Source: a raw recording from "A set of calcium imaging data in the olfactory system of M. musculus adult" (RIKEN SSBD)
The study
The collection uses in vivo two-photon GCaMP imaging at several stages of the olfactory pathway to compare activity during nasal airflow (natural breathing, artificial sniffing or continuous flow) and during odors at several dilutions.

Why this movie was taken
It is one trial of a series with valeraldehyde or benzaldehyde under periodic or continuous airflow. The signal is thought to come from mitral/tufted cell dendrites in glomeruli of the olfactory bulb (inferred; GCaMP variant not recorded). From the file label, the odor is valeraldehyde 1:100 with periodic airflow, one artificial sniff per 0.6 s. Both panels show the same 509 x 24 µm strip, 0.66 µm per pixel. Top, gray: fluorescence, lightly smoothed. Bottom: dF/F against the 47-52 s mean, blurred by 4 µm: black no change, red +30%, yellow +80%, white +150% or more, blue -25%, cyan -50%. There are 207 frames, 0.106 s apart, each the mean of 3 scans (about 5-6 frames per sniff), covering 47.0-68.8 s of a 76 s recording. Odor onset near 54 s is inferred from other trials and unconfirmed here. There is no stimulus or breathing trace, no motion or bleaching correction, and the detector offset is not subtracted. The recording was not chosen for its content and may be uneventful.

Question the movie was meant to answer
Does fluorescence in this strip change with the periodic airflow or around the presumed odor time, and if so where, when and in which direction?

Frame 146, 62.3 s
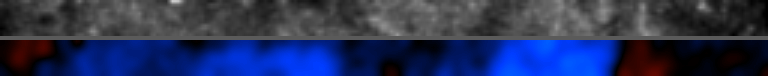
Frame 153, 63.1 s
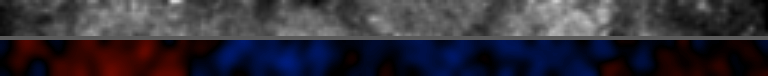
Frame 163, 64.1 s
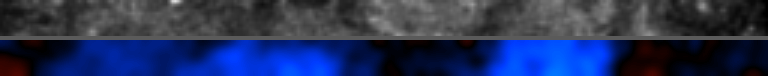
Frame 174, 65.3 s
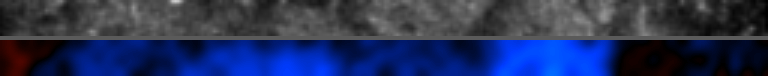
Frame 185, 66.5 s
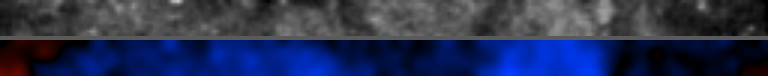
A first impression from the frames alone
The glomerulus most excited by the odor remains the weakest airflow responder for at least six seconds. After about 62 s the second glomerulus peaks mostly at about 8-17% against about 20% before odor, while the first and the flank respond at or above their earlier size (63.2, 65.0, 65.6 s). Its troughs remain as deep as before (65.3 s), so mainly the sniff-evoked peak has shrunk, and it falls earlier than its neighbors (68.2, 68.8 s). If one sensory population carries both odor and airflow responses, odor adaptation should also weaken mechanosensory drive, and this is what such cross-adaptation would look like. GABA-B presynaptic inhibition is an alternative. The cause is inference.

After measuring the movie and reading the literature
Sniff response slightly weaker after odor excites glomerulus
In both periodic-airflow valeraldehyde trials (2 of 2, one strip of one bulb), the glomerulus the odor most steadily excites is afterwards about 6% dF/F dimmer with a 14-15% smaller response to clean-air sniffs for about 6 s, while its two sniff-responsive neighbors are not reduced; why is untested.

What is missing comes first. There is no no-odor trial with periodic airflow, no sensory-terminal imaging, no blocker and no reference dye. The cause cannot be tested here, and slow drift is excluded only in part.

With each artificial sniff of clean air, glomeruli in this strip brighten and dim together. Valeraldehyde raises the second glomerulus (G2) for about six seconds and suppresses the first glomerulus and the flank after a brief onset burst. Afterwards, in 2 of 2 periodic valeraldehyde trials, G2's sniff peak is lower (0.215 to 0.122 and 0.193 to 0.113 dF/F), while the first glomerulus and the flank stay level or grow. The drop is uniform over G2, in 13 of 13 columns in each trial, and appears in even and odd frames alike. Image texture is preserved and clipping is negligible.

The first reader's account needs correcting. About two thirds of the loss is a lower baseline (0.06 dF/F); the sniff-locked amplitude shrinks by 14-15%. Troughs deepen slightly. G2 is not the weakest airflow responder, since the flank and the quiet glomerulus have smaller amplitudes. Its early fall predates the odor.

Several measurements speak against a firm reading. Extrapolating G2's trend from only seven seconds of baseline puts the post-odor values just 1.4 to 2.2 standard errors away. Under continuous flow, G2's later fall with valeraldehyde is what its earlier drift predicts, and with benzaldehyde it fully recovers; neither supports a lasting depression, though neither contains the sniff probe. Amplitude covaries with mean before odor, clearly in one trial, so the smaller sniff response may just accompany the lower baseline.

Periodic benzaldehyde looks like a stronger version but is not a clean test. The remaining rhythm in G2 is shifted by roughly 105-170 degrees, and the flank keeps a large shifted rhythm for seconds, perhaps from odor left in the nose (inference). The first glomerulus loses nearly all its sniff response in both trials though little excited, so loss does not follow visible excitation.

I conclude that one odor-excited glomerulus is probably left briefly depressed. Adaptation of sensory neurons and inhibition within the bulb are both open, and the claim extends to no other glomerulus or odor. Glomerular depression after odor, attributed to sensory neuron adaptation, is published for odor responses (PMC4585128). What remains new is the clean-air probe. I did not find that in print, but the probable source paper (Iwata et al. 2017, cited) could not be read.

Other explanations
1. Bulbar or presynaptic inhibition (including GABA-B) or after-hyperpolarization in mitral/tufted cells, about 35%. For: lower mean and deeper troughs. Against: nothing decisive; not tested.

2. Lower calcium baseline with an unchanged sniff drive, the smaller amplitude coming from indicator nonlinearity, about 10%. For: two thirds of the peak loss is the mean; amplitude covaries with mean. Against: a purely additive shift would leave amplitude unchanged.

3. Slow drift, axial focus shift or bleaching restricted to G2, about 15%. For: extrapolation excludes it only weakly, and the continuous trial 100 shows drift of this size before odor. Against: in 102 and 103 G2's pre-odor slopes are near zero (+0.001±0.003 and -0.002±0.004 per s), neighbors rise, texture is preserved, and it repeats.

4. Residual valeraldehyde in the nose, about 8%. For: after periodic benzaldehyde the flank keeps a large, phase-shifted rhythm. Against: residue should raise G2's mean, and G2's phase relative to G1b is unchanged.

5. Weaker airflow, under 2%. Against: G1 and flank amplitudes are 1.02-1.09 times their pre-odor values.

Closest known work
Nearest paper opened: PMC4585128 (passages), Ogg et al. 2015. GCaMP2 glomerular odor responses (mitral/tufted and some juxtaglomerular cells) fall to about 70% one minute after a 30 s odor and recover by 6 min; attributed to sensory neuron adaptation because nerve-stimulation responses are spared. Same: glomerular depression after odor. Left as new: the probe is clean-air sniffs within seconds, in one glomerulus, 2 trials.

PMC5719977 (passages): mitral cells adapt to a continuous background odor; no airflow probe in those passages.

PMC6597857 (passages): clean-air inhalation responses rare; post-odor transients ascribed to incomplete odor clearance, relevant to rival 4.

PMC8691435 (passages), honey bee: airflow and odor responses overlap in glomeruli; different organism and mechanosensor.

PMC7335155 (passages): odor antagonism in sensory neurons; no post-odor airflow test in those passages.

PMC3027679 and PMC3398873 (abstract openings only): nasal flow reshapes bulbar odor responses in rat.

PMC2227320: recalled lead, not in the open collection.

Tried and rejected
Withdrawn after the check: that the baseline drop repeats under continuous flow in 100. The drift before odor predicts it (0.89±0.06 against 0.92 observed).

Dropped: a fixed-phase six-bin waveform regression, because phase drifts slowly between windows; replaced by per-window sinusoid fits.

Rejected: benzaldehyde as a dose series. The post-odor rhythm in G2 and flank is strongly phase-shifted, and loss does not follow visible excitation: under periodic benzaldehyde G1b, little raised (dF/F max 0.24 and 0.20), loses 98% of its amplitude in both trials, while the strongly excited flank keeps a large rhythm for seconds.

Processing of the raw data: each frame is a mean of 3 scans (5-6 frames per sniff), which clips true peaks, but equally before and after; even and odd frames give the same ratio, and G1 under the same sampling is unchanged. The dF/F baseline of 47-52 s and unsubtracted detector offset set the scale of dF/F, not the amplitude ratio; the gray panel gives the same ratio. No projection is involved. The 24 um strip could hide axial motion, and the excerpt stops at 68.8 of 76 s, so full recovery is not seen.

